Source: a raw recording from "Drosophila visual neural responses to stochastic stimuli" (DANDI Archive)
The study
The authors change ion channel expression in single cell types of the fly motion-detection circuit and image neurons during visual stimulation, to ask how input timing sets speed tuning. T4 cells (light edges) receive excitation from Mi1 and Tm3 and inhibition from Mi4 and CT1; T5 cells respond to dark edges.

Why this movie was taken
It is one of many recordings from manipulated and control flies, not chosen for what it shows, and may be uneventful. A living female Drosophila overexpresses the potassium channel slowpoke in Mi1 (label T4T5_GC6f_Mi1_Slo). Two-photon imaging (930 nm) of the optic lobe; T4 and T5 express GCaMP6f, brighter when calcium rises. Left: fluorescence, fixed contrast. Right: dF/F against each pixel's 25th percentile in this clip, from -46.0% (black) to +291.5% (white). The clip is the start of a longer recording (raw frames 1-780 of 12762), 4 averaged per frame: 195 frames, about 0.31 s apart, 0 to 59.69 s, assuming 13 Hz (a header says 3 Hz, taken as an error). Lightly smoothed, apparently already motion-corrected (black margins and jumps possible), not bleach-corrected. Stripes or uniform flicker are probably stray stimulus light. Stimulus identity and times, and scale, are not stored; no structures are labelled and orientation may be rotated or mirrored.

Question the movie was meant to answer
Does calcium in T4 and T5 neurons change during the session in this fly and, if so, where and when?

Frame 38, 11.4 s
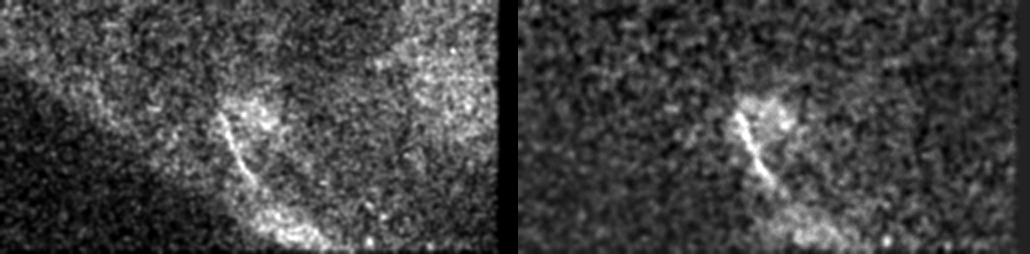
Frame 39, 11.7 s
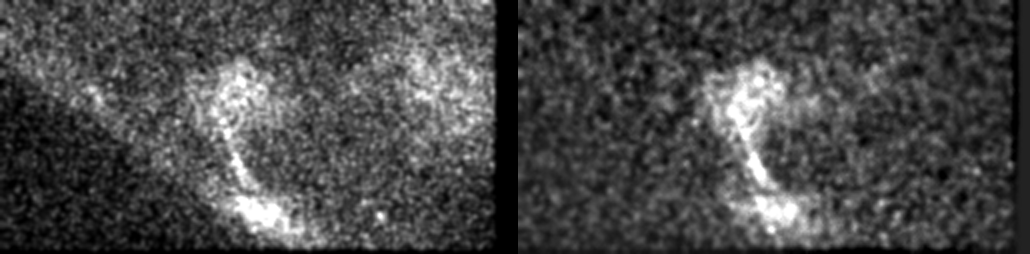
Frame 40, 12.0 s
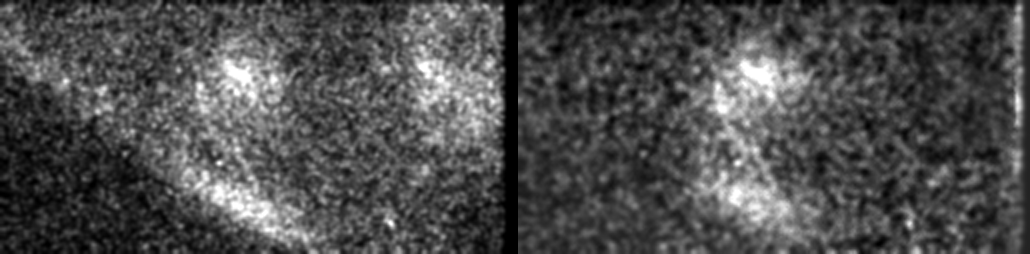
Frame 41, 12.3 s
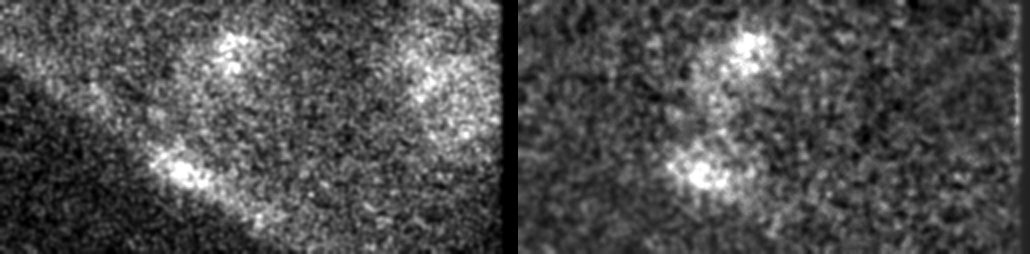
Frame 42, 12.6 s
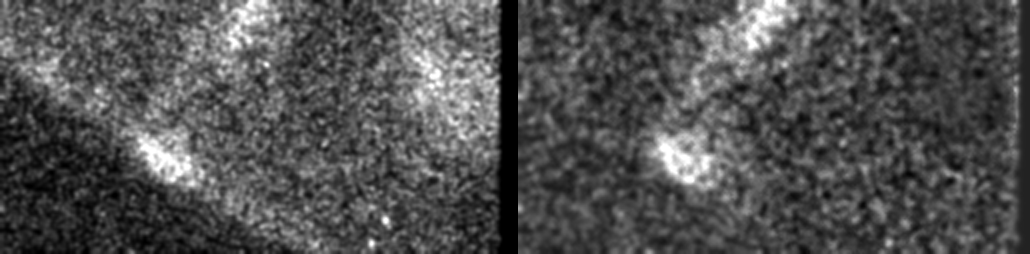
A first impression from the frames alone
Opposite sweeps share one border track but use two parallel, laterally offset inner tracks. Seen: when the border patch sits at nearly the same border site in opposite sweeps (12.6 s and 33.8 s), the inner patch at 33.8 s lies clearly deeper, on the side away from the border. The same sideways offset appears at 34.5 s versus 12.0 s and at 35.1 s versus 11.4 s. It is several times the residual tissue shift judged from the frame margin. At 59.4-59.7 s, with the first direction back, the inner patch returns to the first track, so one-way drift does not explain it. The offset lies mostly across the direction of travel, so calcium lag would not produce it. Known: T4 subtypes for all directions share the dendritic layer, while opposite directions terminate in different lobula plate layers. Inference: the border is a shared dendritic layer and the inner region holds two direction-specific terminal layers. This revises the summary, which placed both directions on one path.

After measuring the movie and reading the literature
Opposite motion directions light separate layers of terminals
In this fly, two opposite sweeps of activity share one strip at the tissue border but run along two side-by-side tracks deeper in, as the known wiring of the fly's motion detectors, with one output layer per direction, would predict.

What could not be tested comes first: there is no layer marker, no stimulus log and no scale, and only the first minute was available. The cell layers are therefore inferred; the tracks are seen.

The first reader noticed that opposite calcium sweeps share one track along the tissue border but use two tracks deeper inside. The pixels agree. When the border patch sits at the same place, the inner patch of the opposite sweep is deeper in 5 of 5 frame pairs, for example x = 114 versus 132 at the same height. Summed over each sweep, the inner ridges are about 17 px apart in 8 of 8 bins, while the border ridges differ by at most 2.9 px. Static spots wander by up to about 4.5 px. When the first direction returns, the ridge is 3.1 px from its first track and 9.5 px from the other: nearer, not identical.

The clip holds a further test. Weaker sweeps at frames 75-82 and 150-155 light only the inner region. They travel the same two ways and use the matching tracks, within 1 px at the median. T5 cells, with dendrites elsewhere and terminals in the same layers, should do this when dark edges move; that reading is an inference.

In other flies, the two tracks separate in 3 of 5 movies, by 32.7, 17.3 and 36.1 px, with travel reversed each time. One is a Tm3-driver control, so the manipulation is not needed. The return test passes in two of these three. In rec_15983398 it goes against the reading: the last sweep lies 21.4 px from its first track, though only three bins were lit before the clip ended. The TNT and CT1-RNAi movies gave no clean opposite sweeps.

Could processing have made this? Averaging four frames blurs along the travel, not across it. Maximum projection was used only for display; the offsets come from single-frame centroids and sums. Motion correction would move border and inner tracks together. The excerpt does truncate the last sweep, which limits the return test.

The best explanation is standard anatomy: a shared T4 dendritic layer and direction-specific terminal layers in the lobula plate. Layers 1 and 2 are likely, not shown. The nearest paper opened, PMC8769539, maps direction tuning of T4/T5 terminals layer by layer with ON and OFF edges; PMC5047565 and PMC6361130 give gratings and anatomy. The source paper could not be opened; its record does not report this. The observation is real, but it is textbook biology and scores low.

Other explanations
Tissue shift or drift: for, static spots wander up to about 4.5 px and the return is inexact (3.1 px). Against, the border ridge differs by at most 2.9 px while the inner ridge differs by about 17. 2%.
Calcium or terminal lag: for, along-track differences at matched border sites (about 0-12 px in y) mostly have the sign lag predicts. Against, the main offset is across the track and survives summing over the sweep. 2% as the main cause.
One broad layer lit unevenly, or axon bundles widening the first track: for, 30% of inner pixels overlap in the main movie, the first sweep's patch is broad, and the last sweep of rec_15983398 is off its track. Against, overlap is 1-2% in the Tm3 control and rec_15983191, and the presumed dark-edge sweeps reuse the tracks. 4%.
Two different neuropils (lobula plate and lobula): against, the tracks are parallel and adjacent, and T4 has no arbor in the lobula. 2%.

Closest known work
Nearest: PMC8769539 (opened). GCaMP6f in T4/T5 terminals, ON and OFF edges, lobula plate layers A-D; layer A averages front-to-back, layer B back-to-front. Same phenomenon in far more detail; it images terminals only.
PMC5047565 (opened): the four cardinal motions activate separate lobula plate sublayers. Same layers; gratings and GCaMP5, terminals only.
PMC6361130 (opened): T4 dendrites only in M10, T5 dendrites only in Lo1, one lobula plate layer per subtype; cites Maisak et al. 2013 for tuning. Same architecture; anatomy in the passages read.
PMC10522332 (opened): similar imaging set-up; no layer map in the passages read.
Not opened, abstract or title only: PMC5582866, PMC6797552, PMC12724164.
Left as new: only that dendrite strip and both terminal tracks are seen together in one clip, an illustration rather than a finding.

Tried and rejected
Whole-image registration as the main stability test: at most 0.3 px but correlated with the margin, so static spots and the border track were used as controls. Whole-field correlations between sweeps: not decisive. First ridge comparison without registration or a strict signal limit in other movies: repeated with registration and rejected frames; the offsets held. Light-versus-dark preference correlation: 0.63, 0.61 and 0.69 in three movies but only 0.18 in rec_15983398. CT1-RNAi and TNT movies: measured in a check, no clean opposite sweeps, so not counted either way.

